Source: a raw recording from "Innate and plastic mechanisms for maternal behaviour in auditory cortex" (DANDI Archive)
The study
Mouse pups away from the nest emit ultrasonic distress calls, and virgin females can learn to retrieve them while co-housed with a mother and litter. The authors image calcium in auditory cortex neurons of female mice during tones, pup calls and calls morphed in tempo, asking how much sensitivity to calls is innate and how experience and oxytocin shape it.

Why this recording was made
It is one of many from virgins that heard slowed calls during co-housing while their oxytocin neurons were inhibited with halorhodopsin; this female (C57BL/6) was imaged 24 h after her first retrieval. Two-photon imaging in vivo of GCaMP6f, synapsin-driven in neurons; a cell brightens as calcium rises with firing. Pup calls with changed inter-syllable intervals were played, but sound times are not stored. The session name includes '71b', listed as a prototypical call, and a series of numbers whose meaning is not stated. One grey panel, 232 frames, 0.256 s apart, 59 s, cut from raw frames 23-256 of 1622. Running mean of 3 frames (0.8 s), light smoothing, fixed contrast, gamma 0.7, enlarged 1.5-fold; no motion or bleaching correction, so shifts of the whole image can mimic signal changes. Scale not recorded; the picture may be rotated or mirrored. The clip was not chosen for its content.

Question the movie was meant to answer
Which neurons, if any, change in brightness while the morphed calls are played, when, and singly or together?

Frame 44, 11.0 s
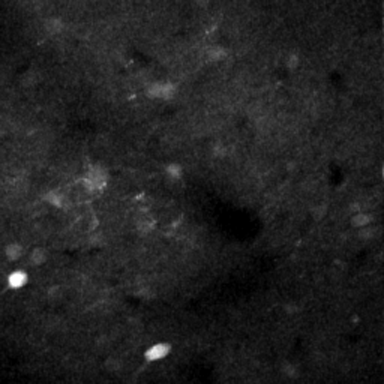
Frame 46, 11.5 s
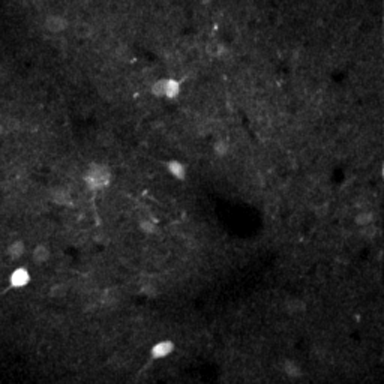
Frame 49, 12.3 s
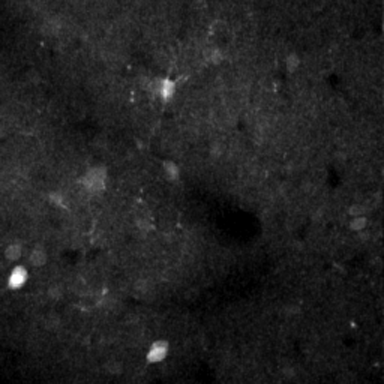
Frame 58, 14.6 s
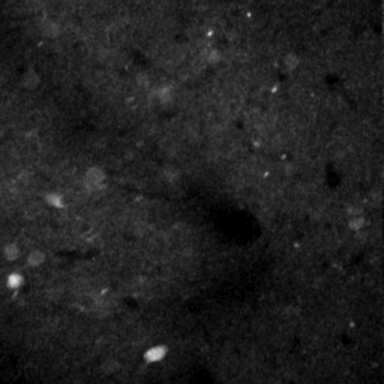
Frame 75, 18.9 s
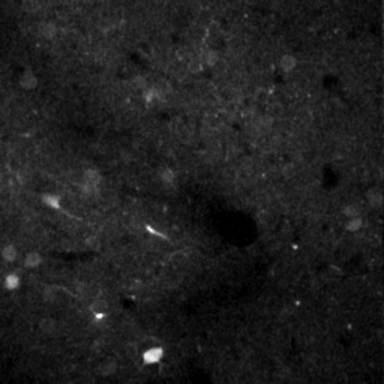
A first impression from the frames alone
Neurite by the vessel brightens roughly every 8-9 s, including early and weak cycles the notes missed. Seen: the notes list peaks near 18.7, 26.9, 36 and 53 s. The sheets add a visible segment at the same place at 10.0 s and a weak recovery at 43.8-45.6 s, between dimmer views at 41.2-42.2 s and 47.1 s. Together these give intervals of about 8-9 s across the clip. The hooked cell's process is visible near most peaks (10.0, 16.9-18.9, 26.4, 35.3 and 52.2 s) but not at 43.8 s. Inference: a slow rhythm of about 0.1 Hz could be vasomotion moving tissue beside the vessel, a repeated sound trial, or slow dendritic calcium. Vasomotion near 0.1 Hz is established in awake cortex. The vessel-side dendrites that accompany the 26.9 and 53 s peaks are absent at 18.9 and 35.3 s, so one revisited depth does not explain every peak.

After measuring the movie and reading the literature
Neurite by vessel fires irregularly, not in rhythm
A thin nerve-cell branch near a blood vessel in one mouse's auditory cortex really does brighten several times a minute, usually together with three to four other small spots, but the flashes are irregular and do not support a steady 8-9 second rhythm or movement of the vessel as their cause.

Three tests that the rhythm claim needs cannot be run: sound times are missing, only 232 of 1622 frames are available, and there is no z-stack. The one strong test that can be run, the same neurite in another recording, came out against it.

The first reader saw a neurite beside a vessel light up every 8-9 s. The brightening is real: 4 of 4 large transients are clear in this clip, about six-fold at the thick end. The rhythm is not supported. Two of three onset intervals are 8.7 and 9.5 s but the third is 15.6 s, and the beat said to fall at 43.8-45.6 s is flat within noise. A spectral peak near 0.115 Hz exists beside an equal one near 0.07 Hz. The 3.4% chance of so good a lattice fit ignores that the lattice was chosen after seeing the data.

The tones movie of the same mouse shows the same field. There the neurite flashes again, at 16.1, 18.2, 22.3, 42.5, 46.6 and 57.9 s, with no 8-9 s autocorrelation peak: 0 of 1 for the rhythm.

Vasomotion is unlikely. The vessel's diameter hardly correlates with the neurite in either movie, although a weak 0.09 Hz vessel peak occurs in the tones movie and a cruder vessel measure dips at two of four events. Imaging depth is steady across 3 of 4 onsets, but was still settling at 17.2 s and could explain the small 10.2 s segment.

The neurite has partners. Two points on the hooked process and one nearby spot rise at 8 of 9 neurite onsets, and a distant segment at 7 of 9. Sites selected in one movie follow the neurite in the other beyond all 1000 random draws. Dendrites of one neuron, cut by the plane, would explain this, but it is inferred: the hooked soma follows at only 2 of 9 and tails beyond the neurite at 3 and 5 of 9.

Could processing create it? The 0.8 s running mean and smoothing stretch the rise and decay, and gamma changes apparent amplitude (I reversed it), but neither can make separate events 8-20 s apart. Excerpting matters most: a 59 s clip holding four events can look rhythmic by chance. A single plane can also make one arbor look like isolated pieces.

Widespread dendritic transients are known (PMC6974354). The record and abstract mention no such neurites; the paper was not accessible. For one neurite in one mouse, this is ordinary irregular calcium activity of untested cause.

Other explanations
1. Separate neurons driven together (about 35%): not excluded; see counts against one arbor. The vessel-side dendrites are probably another cell: they rise at 2-3 of 4 neurite onsets in the calls movie and 0 of 5 in the tones movie, though their tones threshold is raised by a large event near 10 s.
2. Vasomotion (about 3%): vessel diameter SD 0.79 px on 50.7, spectral peak 0.046 Hz, 9% of power at 0.08-0.14 Hz, correlation with the neurite at most 0.22 at lags of -5 to +4 s. Against my reading: in the tones movie the vessel peaks at 0.09 Hz (19% of power), yet correlation is at most 0.17; and a cruder vessel-area measure dips near 26 and 53 s, two of four events. Bright dendrites beside the shadow could cause this (inferred).
3. Imaging-depth change: depth index steady across 3 of 4 onsets (0.864 to 0.873, 0.878 to 0.862, 0.858 to 0.868), but it rises 0.799 to 0.837 at 17.2 s, so depth may contribute there, and possibly explains 10.2 s. Neurite correlation with the index is -0.17 and 0.22, with displacement at most 0.24 in size. Neurite correlation with local background is 0.51, which could be shared neuropil activity, out-of-focus light of the neurite or depth.
4. Sound trials: not testable. Onsets of the 60 most variable sites do not visibly line up on an 8.5 s lattice. About 15% that some events are sound-driven.
5. A true 0.1 Hz dendritic oscillator (about 4%): skips about 43 s and fails in the tones movie.

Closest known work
Nearest opened: PMC6974354 (passages). V1 layer 5 neurons of awake mice; tuft calcium transients are widespread, highly correlated and mostly coupled to trunk and soma. Same: thin branches brighten together. Differs: V1, GCaMP6s, traced cells; here auditory cortex, GCaMP6f, one plane, untraced. Left as new: nothing of principle, only an untraced example in another area.
PMC6664352 (opened, passages): review; branch-limited signals may be global events that did not invade every branch; GCaMP6f single-spike decay about 142 ms. The slower decays here suggest prolonged activity (inferred; frames also averaged over 0.8 s).
PMC9233502 (opened, passages): GCaMP6f tuft and basal dendrites of auditory cortex L2/3 cells, sound-evoked under urethane. Same area and sensor; differs in fear learning, anaesthesia and timed sounds.
PMC12119086 (opened, passages): GFP control for haemodynamic occlusion in two-photon imaging; population changes about 1%, larger in single cells. Bears on rival 2.
PMC11023696 (abstract only): visually entrained vasomotion at 0.25 Hz; not opened.

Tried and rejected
Hand-drawn lines for the hooked process and tail missed the structures and gave negative traces; replaced by event maps. Single-site correlation was inconclusive in the calls movie because only four events exist. Event-map onsets were nudged by hand on the neurite trace (35.0, 51.2, 41.8, 57.7-57.9 s), without viewing other sites, and left out 18.2 and 22.3 s; a count with one automatic rule now includes them, and excludes 57.9 s because the clip ends. The sites scored in a check were picked from the same events, so those counts are descriptive; the independent test is the cross-movie one in a check. Of my three intended control sites in a check, two scored 1 of 9 and 0 of 9; the third, (248,185), scored 4 of 9 but lies on a possible continuation of the neurite and was a poor control. A phase search over all late onsets found no period above its 0.35 threshold. My first report said two tails rise in at least seven of eight events; the fixed-point counts (3 of 9, 5 of 9) do not support that and it is withdrawn.

